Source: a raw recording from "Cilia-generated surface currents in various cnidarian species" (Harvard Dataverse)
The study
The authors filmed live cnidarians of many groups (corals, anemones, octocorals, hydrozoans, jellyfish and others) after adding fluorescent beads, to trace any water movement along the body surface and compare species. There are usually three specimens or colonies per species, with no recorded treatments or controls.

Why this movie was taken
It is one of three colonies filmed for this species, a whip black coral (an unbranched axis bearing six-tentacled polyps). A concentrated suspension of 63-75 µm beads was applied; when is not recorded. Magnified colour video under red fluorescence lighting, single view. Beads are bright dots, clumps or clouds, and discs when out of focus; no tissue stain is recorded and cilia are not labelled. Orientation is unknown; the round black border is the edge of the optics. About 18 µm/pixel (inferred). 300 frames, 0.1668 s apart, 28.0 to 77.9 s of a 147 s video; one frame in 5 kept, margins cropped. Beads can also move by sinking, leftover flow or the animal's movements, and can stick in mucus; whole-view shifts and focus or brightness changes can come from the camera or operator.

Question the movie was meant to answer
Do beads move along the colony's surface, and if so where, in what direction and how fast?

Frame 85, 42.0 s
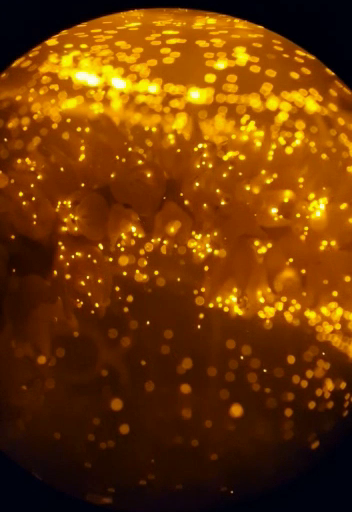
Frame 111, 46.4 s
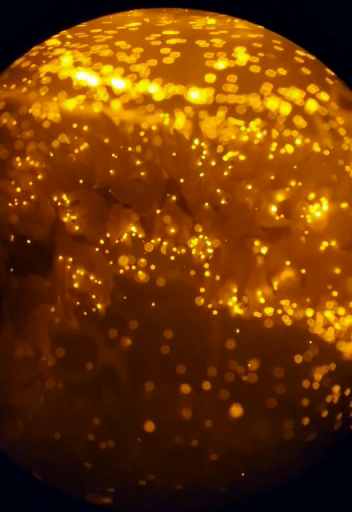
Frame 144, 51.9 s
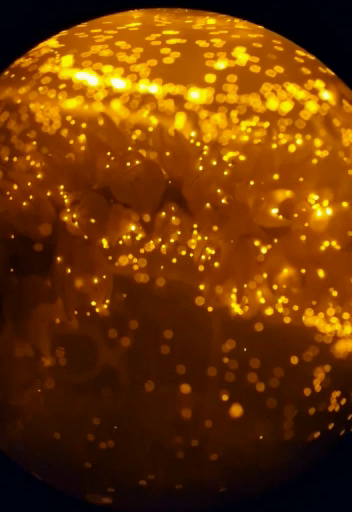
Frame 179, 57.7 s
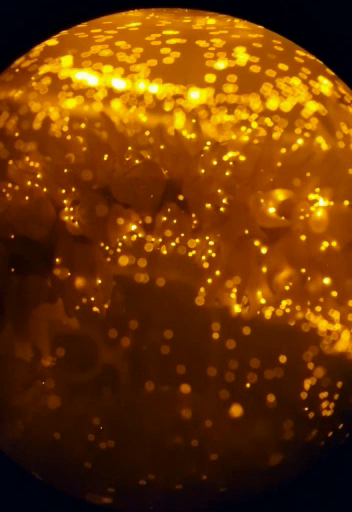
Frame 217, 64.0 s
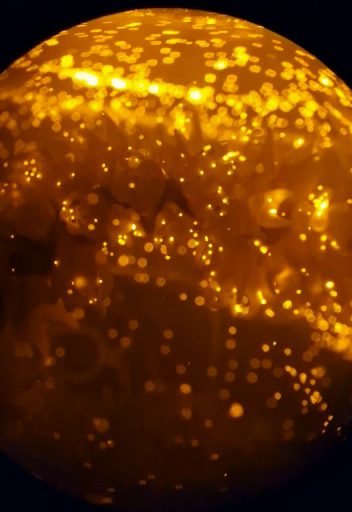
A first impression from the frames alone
The tissue around a dark opening slowly fills with diffuse glow that outlines the opening. Seen: the opening is dark and poorly outlined at 28 s. From about 39 s a glow appears beside it, shifts, and by about 55-62 s forms a bright patch partly encircling the opening, which persists. Inference: the opening could be a mouth or pharynx and the glow beads in the cavity below, seen through translucent tissue. Such a slow rise and retention is not what passing flow gives. Beads settled behind the lobe, or light scattered from nearby beads, could mimic it.

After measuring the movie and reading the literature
Beads vanish into black coral tissue, leaving glow
In one colony of a whip black coral, the patch that seemed to fill slowly with glow is a few separate blurred beads shuttling back and forth in a lobe of tissue, and at another spot a bead was seen to disappear just as a fixed glow stepped up, so beads probably get beneath the surface, though swallowing was not shown.

What this excerpt cannot decide comes first: there is one view, no focus stack and no cilia arrest, so swallowing and ciliary drive are untested. All counts come from one colony; 0 of 2 other movies gave a repeat.

A whip black coral carries small polyps with a raised mouth cone and six tentacles. Beside a dark oval opening, one translucent lobe gains glow while the tissue around it dims. It does not fill slowly. Frame by frame the glow is a few blurred beads that come into view at the left shoulder near frames 62, 116 and 168 and shuttle right and left, turning four times at the same place. The light jumps at 55-57 s; none of 96 comparison boxes jumps as much. I first read the paths as loops, but a check of outbound against return paths does not support that.

A second site supports the first reader's general idea better. On another lobe, free beads gather, most leave, and a fixed diffuse glow remains. A sharp bead then moves onto it and disappears at frames 160-174, and the glow steps from 48 to 81-83 and stays, 8 pixels wide with no sharp bead on top. Of 574 quiet tissue spots, no other reaches that step. This is one event; the bead could still have settled in a pit.

Several results go against burial. The big step at the first lobe has no visible entry at the opening, and blobs first appear on its far side. Two beads that cross the opening are followed by no clear step. Width and brightness are not specific to buried beads. Of 7 testable beads emerging past the lobe's edge, 3 had excess glow on their back-path, so beads behind it are not excluded. An eddy in a pocket under a flap remains about one in four.

The raw frames were used unaveraged for tracking, all are unique, and green saturation is 0.2%, so averaging or repeated frames did not produce this. But a single projection cannot separate inside, beneath and behind, keeping one frame in five can hide fast entries, and the 50 s excerpt leaves out what came before and after.

The source paper describes surface currents only for this species. PMC13319206, which I opened, already shows internal flow in black corals, including whip coral tentacles, and ingestion. What could be new is the genus, the large beads and, if the lobe is a mouth cone, its cavity in a whip coral.

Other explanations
1) About 0.25: an eddy in a groove or pocket beneath an overhanging flap, the dark oval being its open side; beads are outside the body. For: beads are sharp in the oval and blurred beside it; surface vortices are known in black corals; no entry is seen at the main step. Against: edge-bounded light; 35-40 s of confinement; the second site has a step without an obvious flap.
2) About 0.09: beads drifting behind the lobe. For: 3 of 7 testable emerging beads had excess glow on their back-path. Against: four reversals at the same place. Probability raised because the emergence test did not exclude it.
3) About 0.03: light scattered from neighbouring or pinned beads. Against: pinned excess 7,700-9,300 is flat while roof excess doubles; no relation to bead number. For the wider idea: static glow around parked beads does occur in colony movies.
4) About 0.03: focus, gain, or lobe movement, including clearing haze. Against: fixed outlines, tissue dims, 0 of 96 boxes step. Clearing haze does sharpen the opening.

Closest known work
PMC13319206 (opened by passages): SAME: black corals; bidirectional cilia-driven particle movement in gastrovascular cavities and tentacles of Antipathella wollastoni and in tentacles of the whip coral Stichopathes, 0-300 um/s; ingestion of microalgae; particles ejected from mouths. DIFFERS: other genus; 2-3 um algae as tracer; flow in the whip coral's gastric cavity could not be seen because of thick tissue. LEFT AS NEW: if the beads are internal, a new genus and 63-75 um inert beads; if the lobe is a mouth cone, also its cavity in a whip coral. If it is a tentacle, only the genus and bead size.
PMC13111671 (opened by passages): the source; surface flow toward mouths only.
PMC7200650 (abstract only): ciliary vortices outside Porites; relevant to rival 1.

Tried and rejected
Slow smooth filling: rejected. Closed circulation with a fixed sense: withdrawn; signed areas -11 to +71 px2 and path offsets near zero in 3 of 4 segments. Blob width plus brightness as a marker of buried beads: not specific. 'Beads behind never show': previously argued from two beads, now mixed over 7 testable of 11. Neighbouring oval chamber as a firm second case: demoted, gain rank 31 of 378, although its glow does move by eye. Counting beads from light: isolated-bead integral 1,935 (IQR 1,050-3,492) is too variable. One merged track (frames 182-300) replaced by seeded tracking; the L3 track has only 16 of 33 points. Free-bead step speeds: quantised to whole pixels, not used.

